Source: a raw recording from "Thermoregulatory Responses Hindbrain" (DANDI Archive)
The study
The authors image larval zebrafish hindbrain by two-photon microscopy, plane after plane, while a laser heats the fish and its tail is tracked. They ask how hindbrain activity relates to temperature and thermoregulatory behaviour.

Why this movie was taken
It is one of many routine recordings, not chosen for what it shows, and may be uneventful. Fish33, 6 days post fertilisation, is mitfa -/- (pigment-deficient); elavl3-H2B:GCaMP6s +/-; vglut2a-mCherry +/-. The single grey panel shows nuclear GCaMP6s in dorsal hindbrain: round spots are neuronal nuclei, brighter when calcium rises. mCherry is not shown. This is one horizontal plane (13 of 30), 0-493.3 s, 197 frames about 2.5 s apart, each averaging 6 raw frames, so faster changes are blurred. Pixels are 1 µm. Warming fluctuates randomly throughout: listed values start at 22.1 °C, first reach 24.8 °C at 60 s, then stay between 23.7 and 25.7 °C. Tail movements (outside the image) are detected often from 33 to 491 s, for example 88-92, 196-200, 230-236, 268-272 and 450-454 s; small ones may be missed. Contrast is fixed; motion and bleaching were not corrected here. Orientation may be rotated or mirrored.

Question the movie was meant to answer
Does the activity of hindbrain neurons in this plane vary with temperature or tail movements, and if so, where and when?

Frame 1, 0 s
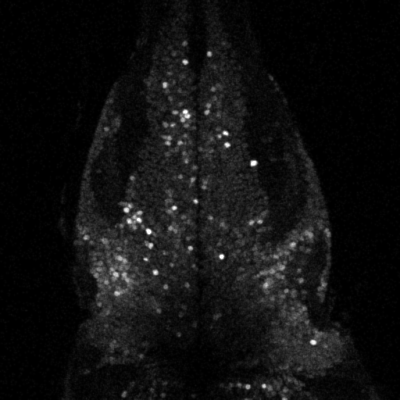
The larval hindbrain turns sensory input into swim commands. In other larval zebrafish work, trigeminal neurons that sense heat in the skin send signals into the hindbrain, where some neurons track temperature or its change and others drive reticulospinal and spinal swim circuits. The laser's fluctuating heat probes that conversion, and the tail reports its output.

H2B anchors GCaMP6s in neuronal nuclei, so each spot is one neuron, and its slow nuclear signal reports recent firing summed over seconds. Two halves of densely packed neurons flank the midline, with dark lateral zones that are probably neuropil, where axons and dendrites meet but nuclei are scarce. The narrow end is probably caudal, toward the spinal cord; the broad end probably reaches the cerebellum.

At 22.1 °C, before the first listed warm value and any detected tail movement, most neurons are dim. A scattered minority are bright: small groups beside the midline, a lateral cluster much stronger on one side, and more neurons in the broad lateral regions. These cells may be spontaneously active or responding to laser onset, but one frame cannot separate high calcium from high expression. The side difference could also reflect a slightly tilted plane.

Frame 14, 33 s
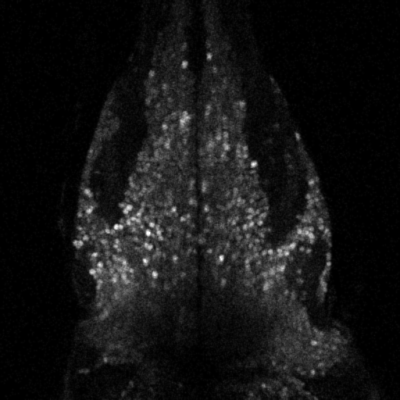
Hindbrain neurons on both sides are recruited almost together as the fish makes its first detected tail movement. Through 28 s most neurons stay dim and the bright minority largely persists, so those cells are probably tonically active or strongly expressing, which argues against a brief response to laser onset. One neuron beside the midline fades and returns, as real activity would.

By 33 s, many previously dim nuclei brighten through the medial columns, along the neuropil edges and in the lateral bands toward the broad end, while the broadest part beyond stays mostly dim. This fits a swim command spreading through premotor circuits, together with feedback from the movement. Listed temperatures hold between 22.9 and 23.2 °C from 10 to 30 s, so a sharp warming step is an unlikely trigger, although slower integration of the laser's heat is possible.

The brain also moved: nuclei are smeared and landmark cells slightly displaced. Smearing should dim cells, so widespread brightening suggests calcium entry, although a shift in depth could have swapped in some neurons.

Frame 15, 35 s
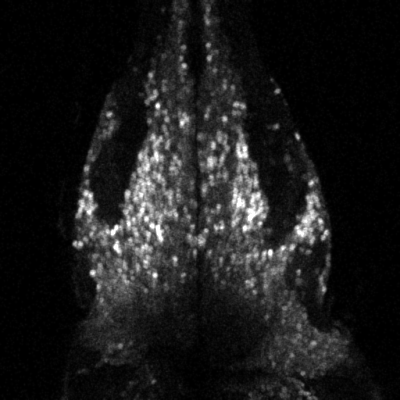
The hindbrain's response to the first detected movement is now much stronger and has a clear layout. Neurons on both sides brighten most in dense longitudinal bands along the inner neuropil edges, in the clusters at the outer rim, and in thin rows beside the midline at the narrow end. Neurons between the midline and these bands respond more patchily, and the broadest part stays dim, so this is not a uniform gain in brightness. Nuclear GCaMP6s rises slowly, so these cells probably report firing that began around the movement. The bilateral pattern fits swim-related premotor activity, movement feedback or arousal; warming is a weaker candidate, because the listed temperature only moves from 23.0 °C at 30 s to 23.6 °C at 40 s.

The brain is probably still moving, since some nuclei are stretched. Several bright cells at 33 s, including one at a neuropil edge, are gone 2.5 s later, faster than nuclear GCaMP6s usually decays. A depth shift therefore probably explains more of the 33 s pattern than I allowed.

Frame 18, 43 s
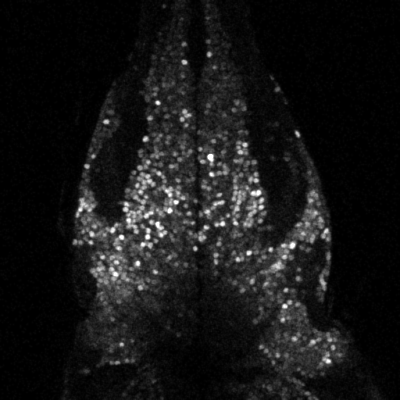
The neurons recruited around the first detected movement reach their peak near 38 s, then fall back together. With the brain steadier, the bands along the inner neuropil edges resolve into many separate bright nuclei on both sides. The same nuclei dim in place by 43 s, as do the thin rows at the narrow end. This supports a real calcium rise and decay in these bands, with depth shift a lesser contributor than I suggested at 35 s. Firing has probably dropped, with slow calcium clearance and GCaMP6s unbinding shaping the decline.

Recovery is uneven: a large bright spot beside the midline, perhaps two touching nuclei, stays bright while its neighbours fade, and lateral neurons toward the broad end hold or gain signal. They may fire longer or belong to a later network, such as cerebellar neurons.

A transient this brief fits movement or arousal better than steady temperature tracking, although a response to the rate of warming remains possible.

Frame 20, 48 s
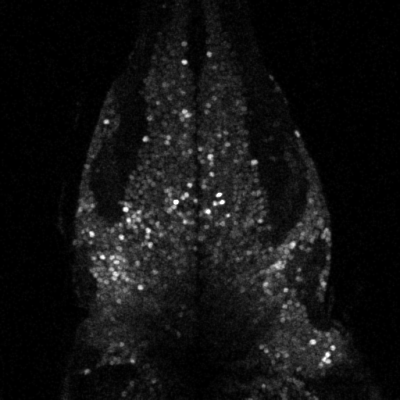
Most neurons recruited around the first detected movement have nearly finished recovering, while a small bilateral group beside the midline becomes more active. The bands along the inner neuropil edges fall by 45 s and are close to the dim background by 48 s, fitting an end to the shared drive followed by calcium clearance. The large bright spot beside the midline only lagged: it fades by 48 s.

A few neurons on each side, level with the broader end of the bands, brighten over both steps as their neighbours dim. Landmark nuclei stay in place, so a depth shift is an unlikely cause. These cells may be released from inhibition after the movement, or belong to a separate circuit, perhaps oculomotor or heat-driven; this interval cannot tell which.

Laterally, one cluster stays active on one side, and a handful of neurons remain bright at the broad end on the other as their neighbours fade. Activity has thus narrowed to selected cells.

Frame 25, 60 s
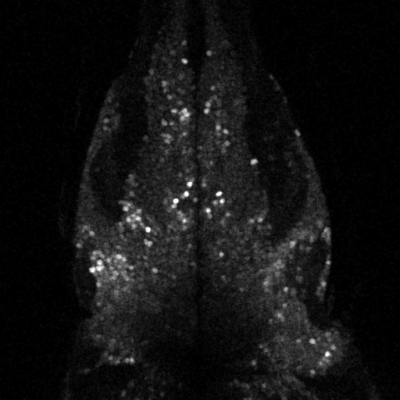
Activity keeps concentrating in a few neuron groups as the movement-linked bands go quiet. The small group beside the midline gains most of its strength by about 50 s and then holds it on both sides to 58 s, so sustained drive or mutual excitation probably maintains it after that first response ends. Because both halves stay active together, alternating left-right turning circuits are an unlikely source. A compact cluster at the broad end of one neuropil also brightens to about 55-58 s with little counterpart opposite, and nearby outer lateral neurons dip, then brighten from 55 s.

At 60 s the pattern changes abruptly. Several midline-group members fade or disappear, while scattered neurons appear in both medial columns toward the narrow end. The next detected movement starts at 61 s and nuclei are already softened, so brain movement, probably with a shift in depth, explains much of this change and new recruitment is uncertain.

Warming is a poor explanation for the group's rise: the listed temperature is 23.6 °C at 40 s and 23.4 °C at 50 s, and reaches 24.8 °C only at 60 s. Post-movement or spontaneous activity fits better.

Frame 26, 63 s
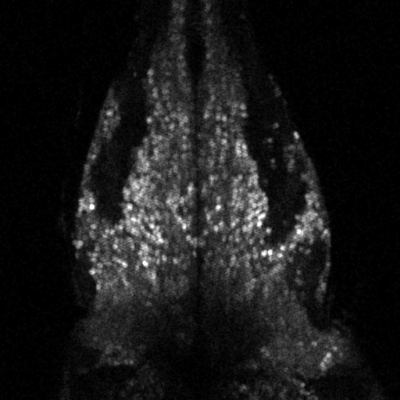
The hindbrain recruits the same broad bilateral network as at 35 s, because a second bout of tail movement, detected at 61-63 s, has engaged it. Within 2.5 s, neurons fill the bands along both inner neuropil edges and the outer-rim clusters, and thin rows beside the midline light up at the narrow end, while the broadest part again stays mostly dim. The repeated layout points to a stereotyped premotor or movement-feedback circuit rather than random spontaneous firing.

Smeared nuclei indicate brain movement, and the bright cell at one neuropil edge that vanished after 33 s has vanished again, so brief depth shifts accompany these bouts. The midline group looks dimmer and rearranged, but motion prevents calling this silencing.

The listed temperature climbs from 23.4 °C at 50 s to 24.8 °C at 60 s, so heat may have helped trigger the bout. The similar burst at 35 s came at about 23 °C, however, so such warmth is not required.

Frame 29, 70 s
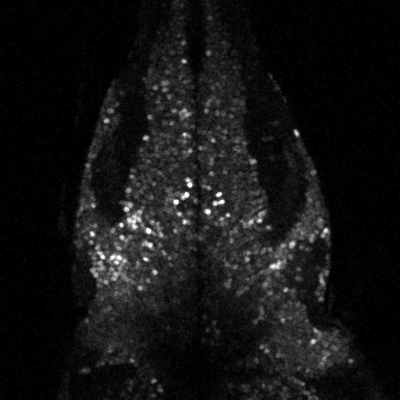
The hindbrain repeats the sequence that followed its first detected movement: a broad bilateral response peaks, then gives way to a few selected neuron groups. The bands along both inner neuropil edges peak near 65 s, dim in place by 68 s and approach background by 70 s, as do the thin rows at the narrow end. The fish has stayed at 23.7 °C or above, so this brief burst fits swimming or arousal better than sustained warmth, though a response to changing temperature remains possible.

The midline group outlasts the burst. Its nuclei are dimmest at 63 s, while they are smeared, and by 65 s most have already regained roughly two-thirds to four-fifths of their 70 s brightness. Most then stay strong on both sides to 70 s, although several dip together at 68 s and return, as a small change in depth would cause. The weakness at 63 s was therefore probably mostly brain movement; inhibition by the swim, followed by release, could add to it but is not needed. Neurons near the broad end also stay active, more strongly on one side, so recovery is again uneven.

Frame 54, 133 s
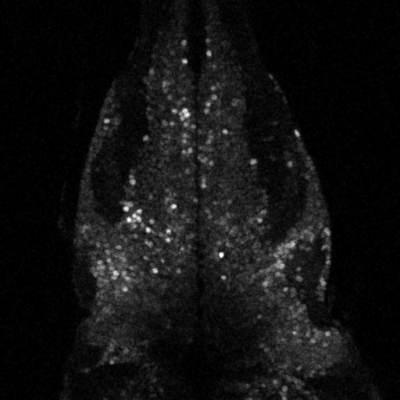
The midline group shuts down during this interval, one side before the other. Its neurons stay strong on both sides until the 88-92 s movement, blur at 91 s and partly reappear at 93 s. One side then fades by about 98 s, while the other keeps several active members to 108 s and loses most by 113 s. Landmark nuclei are back in place, so lost drive is likelier than a lasting depth shift. In other larvae, hindbrain turning circuits favour one side at a time (PMC4841782), so the unequal decay weakens my case at 60 s against them. Listed temperatures stay warm, so the group does not simply report steady warmth.

The same movement again recruits neurons along both inner neuropil edges, chiefly toward the broad end, and they largely recover by 101 s. Activity then grows toward the narrow end, at 113 s mostly on one side of the midline.

A movement detected at 119-122 s brightens both midline rows and both edge clusters, which peak at 121-126 s and subside by 133 s. One isolated neuron near the broad end then lights up. It was bright in the same place at 0 s and just before the movements at 33, 61 and 88 s, so it is probably firing, perhaps in preparation to move.

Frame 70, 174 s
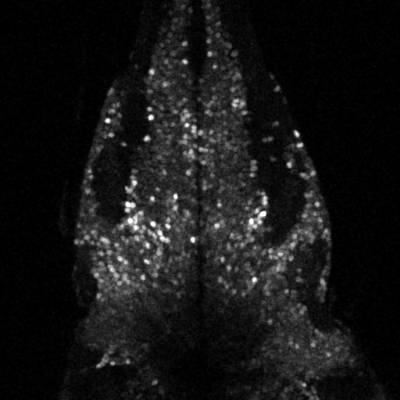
The same neuron groups along the inner neuropil edges are engaged with each bout of tail movement, then become part of a wider recruitment. They are bright on both sides from 136 to 141 s, with the movements detected at 134-136 and 140 s, weaken through 154 s while none is detected, and recover by 166 s after those at 157 and 162-163 s. Several cells active at 141 s return in the same places at 166 and 174 s, which supports a recurring ensemble. It is lopsided between bouts: one side's cluster stays active throughout, while its counterpart nearly fades at 154 s. That side probably has extra sustained drive, though a tilted plane could exaggerate the difference.

By 174 s, just after the 171-172 s movement, activity also fills the outer rim, the medial columns toward the narrow end, and medial territory toward the broad end, resembling earlier movement-linked bursts. The brain smeared at 171 s, and new nuclei in one neuropil with losses at the broadest end suggest that some depth shift contributes.

The isolated neuron at 133 s is gone by 141 s. It peaked just before and at the 134-136 s movement, as it had before earlier ones, so brief pre-movement firing is likelier than a cell passing through the plane.

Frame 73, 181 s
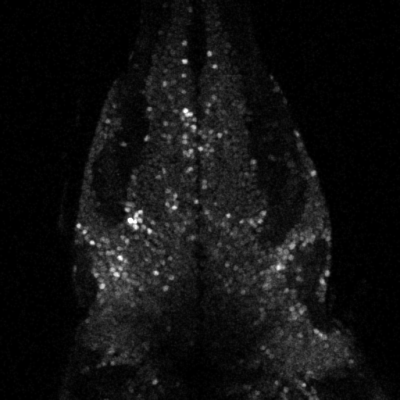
The broad bilateral recruitment that followed the 171-172 s movement is subsiding, leaving activity in a few neuron groups. Through 176 s, neurons in the medial columns, at the outer rim and toward the broad end dim largely in place, fitting falling drive and calcium clearance after the bout. The edge clusters then part: one side keeps a compact bright core at 181 s, while its counterpart drops to a few moderate cells, so the one-sided sustained drive suggested at 174 s probably persists.

Neurons lining the midline toward the narrow end resist the decline. Several strengthen by 176-179 s, mainly on one side, and a few remain bright at 181 s, so they probably receive separate or longer-lasting input.

Between 179 and 181 s several nuclei vanish and others appear at the rim, too abruptly for calcium alone, although the brain hardly moves within the plane. The nuclei in one neuropil also fade. The brain is therefore probably settling back in depth after the movement, and part of the 174 s breadth was depth shift.

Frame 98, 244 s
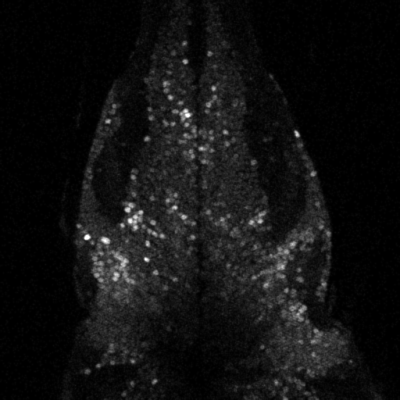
Two bouts of tail movement each coincide with renewed hindbrain recruitment, strengthening the link to swimming or arousal. Around the 196-200 s movement, neurons brighten on both sides along the inner neuropil edges, through the medial columns and in rows lining the midline, peak at 201 s and largely recover by 211 s. During the 230-236 s movement the edge clusters and a compact group straddling the midline toward the narrow end rise to a peak at 237-239 s. The bands respond about as strongly as at 201 s, and the group near the narrow end fades by 244 s, so the second bout engages the network to a similar degree. The isolated neuron near the broad end brightens shortly before both bouts.

The edge clusters differ in their drive. One side stays bright throughout, while its counterpart rises with each movement and falls close to background between, so it probably receives mainly movement-linked input on a lower baseline. High expression may add to the steady side's brightness.

Some members of the earlier midline group return on one side from 201 s, peaking near 209 s. Two lateral neurons bright at 244 s were switched on by 237 s and had also stayed on for over 10 s after the 88-92 s movement, so they probably carry a prolonged post-movement signal.

Temperature stays warm throughout, so sustained warmth alone cannot explain these brief bursts; changing temperature could still contribute.

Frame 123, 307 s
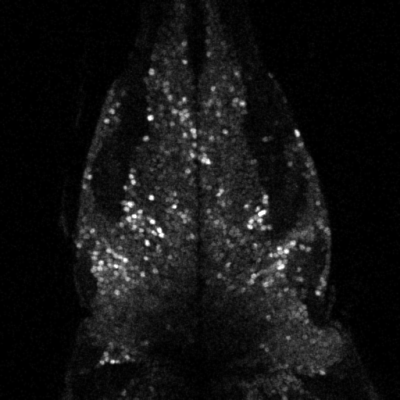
The neuron clusters at the inner neuropil edges switch on together several times, and each rise accompanies a detected tail movement. Both sides brighten at 252-254 s after the movement at 250 s, at 269-277 s with those at 268-272 and 275 s, at 282 s after that at 280 s, and at 307 s with that at 304-306 s. The less steady side fades near 267 s and 294 s, in gaps between movements, while its partner keeps a substantial signal, supporting movement-linked or arousal input on a lower baseline.

The diagonal row of neurons medial to the steadier cluster follows the same bouts, bright at 272, 282 and 307 s, so it belongs to the ensemble. At 307 s it is brighter than most of the core, and a compact group beside the midline and scattered medial cells also brighten.

The older midline group returns meanwhile. A few members on the steadier side brighten by 287-294 s, then members on both sides are strong at 300-305 s after the 296-298 s movement, and most have faded by 310 s. The two lateral neurons bright at 244 s dim by 254 s and partly return at 262 and 284 s in the same places, so their activity is probably intermittent rather than a single passing depth shift.

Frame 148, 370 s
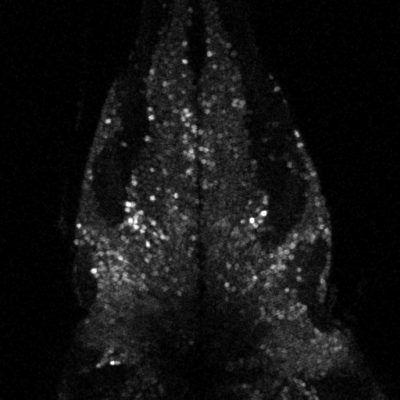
The neuropil-edge clusters switch on together repeatedly between 307 and 370 s, each time with a detected tail movement: modestly at 322 and 330 s after movements at 320 and 327-328 s, and more strongly at 337 s after 335 s and at 367-370 s after 365-367 s. The quiet phases at 317 and 360 s fall in gaps before the movements at 320 and 361 s. The less steady side nearly disappears in those lulls, while its partner keeps a compact active core, so the pattern of shared movement-linked drive on unequal baselines holds. A bout at 351 s recruits the clusters only weakly, so response size varies between movements.

The diagonal row beside the steadier cluster fades by 317 s, recovers at 337 s and is nearly as bright at 367 s as at 307 s, so it is recruited in proportion to the clusters. Nuclei also reappear in one neuropil at 337 and 370 s, as at 174 s. Either those neurons share the clusters' drive, or movement shifts the brain in depth and exaggerates each episode.

Neurons beside the midline toward the narrow end stay active through most lulls, mainly on one side, suggesting separate, sustained input. Around 350-355 s other medial cells stand out, including members of the old midline group on one side, which may again be responding to the bout.

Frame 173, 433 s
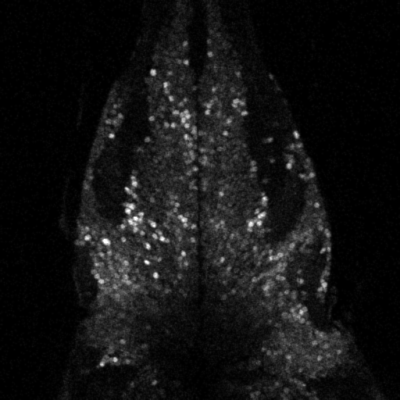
The neuropil-edge clusters go through three more main shared activations, all with detected tail movements. After a lull at 380 s, when the less steady side almost disappears, both clusters rebuild with the movements at 382 and 389-391 s and peak at 403 s with those at 398 and 402 s. They weaken by 410 s, peak again at 415-418 s with the 412-415 s movement, fall to a deep lull by 428 s, and are strong at 433 s during the 431-433 s movement. The diagonal row beside the steadier cluster follows the same course, so it is a regular, graded member of the ensemble. Fewer nuclei show in the neuropil at 403 s than at 433 s, so depth shift is a lesser contributor to the 403 s episode and may exaggerate the latest one.

Midline neurons toward the narrow end join these peaks, mainly on one side. As the 415-418 s response fades, a small group beside the midline opposite the steadier cluster brightens at 418-425 s. Its nuclei lie where the earlier midline group lay, which was also active after previous movements, so this is probably that group returning rather than a new ensemble. Lateral cells near the broad end brighten at about the same time on both sides, and most have faded by 433 s.

With every activation tied to a movement, swimming or the arousal around it explains this interval better than warmth.

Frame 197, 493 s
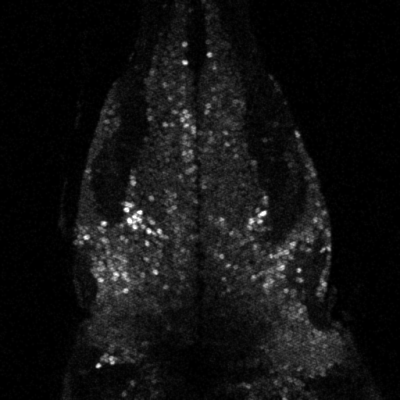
The neuropil-edge clusters end the recording as they have behaved since the first minute: together when the fish moves, unequally between bouts. Both are bright at 443 s after the 439-441 s movement. They dim by 451 s, then give one of their strongest late responses at 456 s, at the end of the 450-454 s movement, after smearing at 453 s hides individual cells. By 463 s the less steady side is nearly silent while its partner keeps a compact core. Both partly recover at 473-476 s with the movement at 472 s, fall at 483 s and are strong again at 493 s, as is the diagonal row, after the last detected movement at 491 s. Few neuropil nuclei show then, so depth shift adds little to that final rise.

A small group at the broadest end on the steadier side also dims in the lulls and returns at 493 s, so it may share this drive. The lateral cells bright at 463 s were already on by 456 s and include the pair seen after earlier movements, so they probably fire for 10 s or more after some bouts.

Overall, this plane's activity tracks movement or the arousal around it. Warmth has at most a narrow footprint: a neuron just lateral to the steadier cluster is brighter in warmer than in cooler periods, including near 476 s, but most of its neighbours are not.

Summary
The larval hindbrain turns sensory input, including heat, into swim commands. Nuclear GCaMP6s reports its neurons' firing slowly, over seconds. At 0 s most neurons are dim, apart from a minority that are probably tonically active or strongly expressing. Around the first detected movement (33 s), neurons on both sides brighten along the inner neuropil edges, at the outer rim and in rows beside the midline, peaking near 38 s and largely recovering by 48 s. A similar burst with the 61-63 s movement peaks near 65 s. Between and after these bursts a bilateral midline group is active (about 45-88 s), then falls largely silent by 113 s, with briefer returns near 209, 302 and 420 s. From 88 s on, activity centres on two neuropil-edge clusters and a diagonal row, which rise together with tail movements, for example at 121-126, 141, 174, 201, 237, 282, 307, 337, 367, 403, 417, 433 and 456 s. Between bouts one cluster stays active while its partner fades. Brain movement and depth shifts probably exaggerate some episodes, notably at 33, 174 and 433 s.

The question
Yes for movement; only weakly for temperature. Every sharp rise of the less steady cluster falls within about 3 s of a detected movement, and nearly all of the 34 listed movements are accompanied by one. The link reaches the midline rows, outer rim and broad end more weakly. Other larvae also show hindbrain neurons locked to swimming (PMC6134141). Frames 2.5 s apart cannot separate command, feedback and arousal. Motion accompanies swimming, so some brightening is depth shift, but nuclei that decay in place over several seconds support real calcium. Temperature explains little of the clusters' activity. A neuron just lateral to the steadier cluster is about 1.8 times brighter above 25.2 °C than below 24.3 °C after 100 s, in both halves of the recording; a few cells beside the midline and at the broad end lean the other way. These are candidates only, because temperature is known here every 10 s and depth could drift with heating.

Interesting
First, the edge clusters share activations but differ in baseline (154, 267, 360, 463 s). One may receive extra tonic drive. The asymmetry in this plane is clear; its cause is uncertain, since tilt or expression could contribute. Compare matched nuclei in adjacent planes and across fish, with turn direction.

Second, some neurons keep times other than the bout itself. The midline group outlasts the first two bursts and returns after some later movements; a lateral pair stays on for 10 s or more after some (93, 237, 456 s). One isolated neuron near the broad end often brightens a few seconds before a bout (61, 88, 134, 196, 230, 296, 472 s). It could prepare swims or belong to an eye-movement circuit: in other larvae, hindbrain cells rise seconds before saccades (PMC8260785). Confidence is moderate in the activity and low in the pre-movement link, because this cell was picked out of hundreds and sometimes fires with no bout following. Track eyes and tail together, then silence these cells optically.

Third, the broad bands of 38 and 65 s shrink to a small fraction by 93 s and then stay small. The network may adapt to repeated warming or swimming, or the first bouts may have been stronger or more alarming. Another fish that hardly moved gave an equally large burst at 170 s as at 28 s, so simple adaptation to minutes of warming is not general. Confidence is low. Compare motion-corrected responses for swims matched in strength, early and late, with and without heating.

